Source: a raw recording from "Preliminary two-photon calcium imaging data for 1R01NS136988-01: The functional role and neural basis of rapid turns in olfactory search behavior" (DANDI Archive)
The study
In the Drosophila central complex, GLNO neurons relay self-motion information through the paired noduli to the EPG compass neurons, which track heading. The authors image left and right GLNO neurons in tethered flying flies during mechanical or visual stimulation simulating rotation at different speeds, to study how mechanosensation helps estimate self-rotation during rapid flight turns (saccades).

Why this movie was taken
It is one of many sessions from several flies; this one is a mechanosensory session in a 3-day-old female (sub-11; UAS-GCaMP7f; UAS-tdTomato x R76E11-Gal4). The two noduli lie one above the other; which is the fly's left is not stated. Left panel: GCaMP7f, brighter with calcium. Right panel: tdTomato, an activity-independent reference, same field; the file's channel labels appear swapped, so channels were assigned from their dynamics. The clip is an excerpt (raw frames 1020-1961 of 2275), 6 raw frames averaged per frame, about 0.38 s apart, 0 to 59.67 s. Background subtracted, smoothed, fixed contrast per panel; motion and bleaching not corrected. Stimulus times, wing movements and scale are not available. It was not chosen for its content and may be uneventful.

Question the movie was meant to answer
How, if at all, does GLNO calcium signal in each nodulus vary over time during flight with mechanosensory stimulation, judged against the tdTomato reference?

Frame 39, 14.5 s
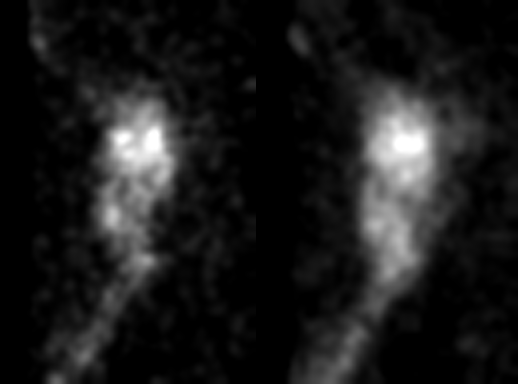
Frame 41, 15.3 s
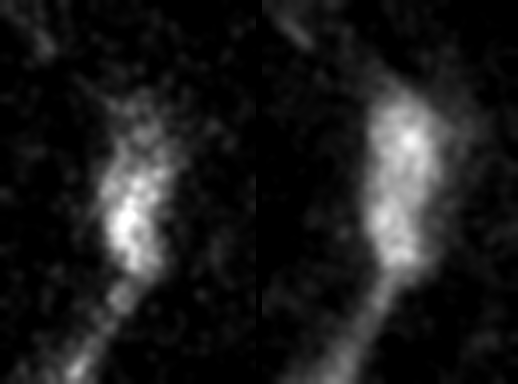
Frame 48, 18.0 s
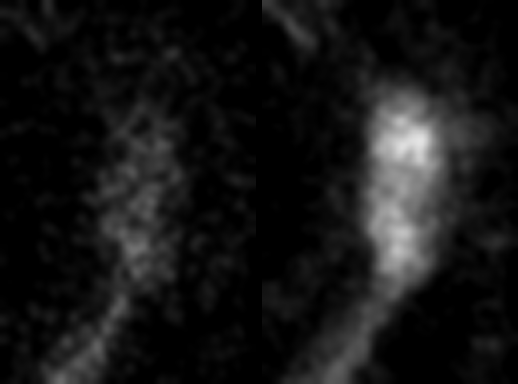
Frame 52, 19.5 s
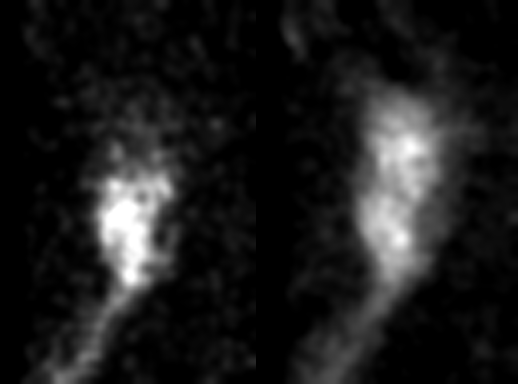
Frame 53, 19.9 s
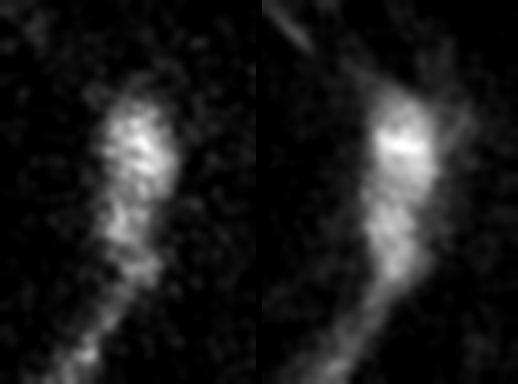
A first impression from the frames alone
Lower-to-upper switches can be single-step flips, while upper-to-lower switches pass through an intermediate state. Frames and notes: the upper side takes over from a strong lower burst within one 0.38 s frame at 14.2-14.5, 19.5-19.9, 37.5-37.9 and 57.8-58.1 s. Switches the other way take two or more frames, usually with the upper falling before the lower rises (5.7-6.5, 14.5-15.3, 18.7-19.5, 38.3-39.0, 58.1-59.7 s). Some lower-to-upper switches are also gradual (9.9-10.7, 42.1-42.8 s), so this is a tendency. Inference: the two GLNO populations may be coupled unequally, or the turn drive may be sawtooth-like, with a fast reset in one direction. The notes describe single abrupt and gradual handovers but never compare the two directions across the clip.

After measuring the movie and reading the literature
No reliable speed difference between switch directions
In a flying fruit fly, two halves of a turn-sensing brain structure take turns being active; 6 of 11 hand-overs one way against 3 of 12 the other way were sudden, a difference that chance could give and that was not significant in another recording of the same fly or in four other flies.

The decisive test, switching time at the raw 15.7 Hz rate aligned to wing and stimulus records, could not be run. What follows uses six-frame averages and about 60 s of each session.

GLNO neurons carry self-motion information to the fly's heading circuit, and the two noduli alternate here while tdTomato varies by only 6-7%. Alternation appears in all six movies and fits known anatomy and physiology: GLNO provides input to PEN neurons (PMC9477501), whose left and right noduli follow turning in walking flies (PMC5440168).

The first reader proposed that lower-to-upper hand-overs can be instantaneous while the reverse pass through an intermediate state. All four cited flips exist. Under one rule for every reversal, 6 of 11 lower-to-upper and 3 of 12 upper-to-lower crossings took one frame (p = 0.21). The 20-80% times were 1.66 and 1.68 frames (p = 0.96), and neither the intermediate dip nor the order of fall and rise differed detectably. Two intervals listed as gradual contain one-frame crossings.

The measure can find a real asymmetry: within single noduli 36 of 113 rises, but only 1 of 110 falls, took one frame. Abrupt rise and slow decay are therefore common, and which flips look single-step also depends on averaging. In simulation an instantaneous reversal scores as one step only 50-63% of the time. Averaging could thus have produced the one-versus-two-frame contrast, though it should not favour a direction; the short excerpt, with 23 reversals, allows a chance lean.

Zero of five other movies show significantly faster lower-to-upper reversals. The same fly's second session gave 2.33 and 2.58 frames (p = 0.80); sub-10 ran the other way (uncorrected p = 0.017).

Several results go against my reading. Steps in this movie are positively skewed (sign-flip p = 0.022), upper rises are one-frame in 4 of 8 cases against 1 of 14 for lower rises, and the losing side falls more steeply in lower-to-upper switches when both sub-11 sessions are pooled (p = 0.048). Raw GCaMP gives 6 of 10 against 2 of 11 single-step (p = 0.079), and all nine region choices lean the same way. These tests are uncorrected; the skew is significant in only one of six movies. Power was 0.72 for a one-frame difference and 0.27 for half a frame.

Seen: alternation and individual abrupt flips. Not established: a direction-dependent speed, even in this fly. Untested: unequal coupling and sawtooth turn drive. A session-specific run of abrupt turns, or a steeper upper onset, remains possible. The record reports no such comparison.

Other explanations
(1) In this session the turns or stimulus favouring the upper side were more abrupt (about 15%). For: step skew p = 0.022, 4 v 0 steps above 1.0. Against: durations alike, skew absent in 142 (p = 0.37). Untestable without stimulus and wing records.
(2) Steeper upper onset in this session, from ROI, plane or cell differences rather than turn drive (about 8%). For: single-step rises, upper 4 of 8, lower 1 of 14. Against: in 142, 6 of 12 v 4 of 9; winner's rise step 0.50 v 0.45, p = 0.58.
(3) Unequal coupling of left and right GLNO (about 4%). For: pooled loser-fall step in sub-11, p = 0.048. Against: one of many uncorrected tests; durations and step fraction do not recur in the same fly. Coupling was not measured.
(4) Motion, clipping or reference artefact (about 1%). Against: checks.

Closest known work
Nearest opened: PMC5440168 (passages read). P-EN calcium in the left and right noduli mirror-symmetrically follows turning velocity in walking flies. Same: paired-nodulus turn signal. Different: P-EN not GLNO, GCaMP6f, walking; no hand-over speed comparison in the passages read. PMC9477501 (passages read): connectome, four GLNO neurons giving input to PEN neurons; anatomy, no dynamics. PMC6283239 (abstract opening only; not opened): nodulus cell-type catalogue. Left as new: only the directional difference in hand-over speed, which is not established here.

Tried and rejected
Three thresholds, ratio and raw traces; 20-80% times, largest-step fraction, summed trough, lag, power and binning simulation; step skew; nine ROI/scaling variants, one at p = 0.04. Pooled steps above 1.0 in six movies: 17 up, 9 down, p = 0.17; above 0.8: 33 v 29, p = 0.70. Pooled 20-80% time: six movies +0.41 frame (L>U slower), p = 0.08; sub-11 sessions -0.06, p = 0.88. GCaMP7f kinetics search found nothing useful, so simulated decay constants are assumptions. Projection: each movie is described as one imaging field; scan depth is unknown.

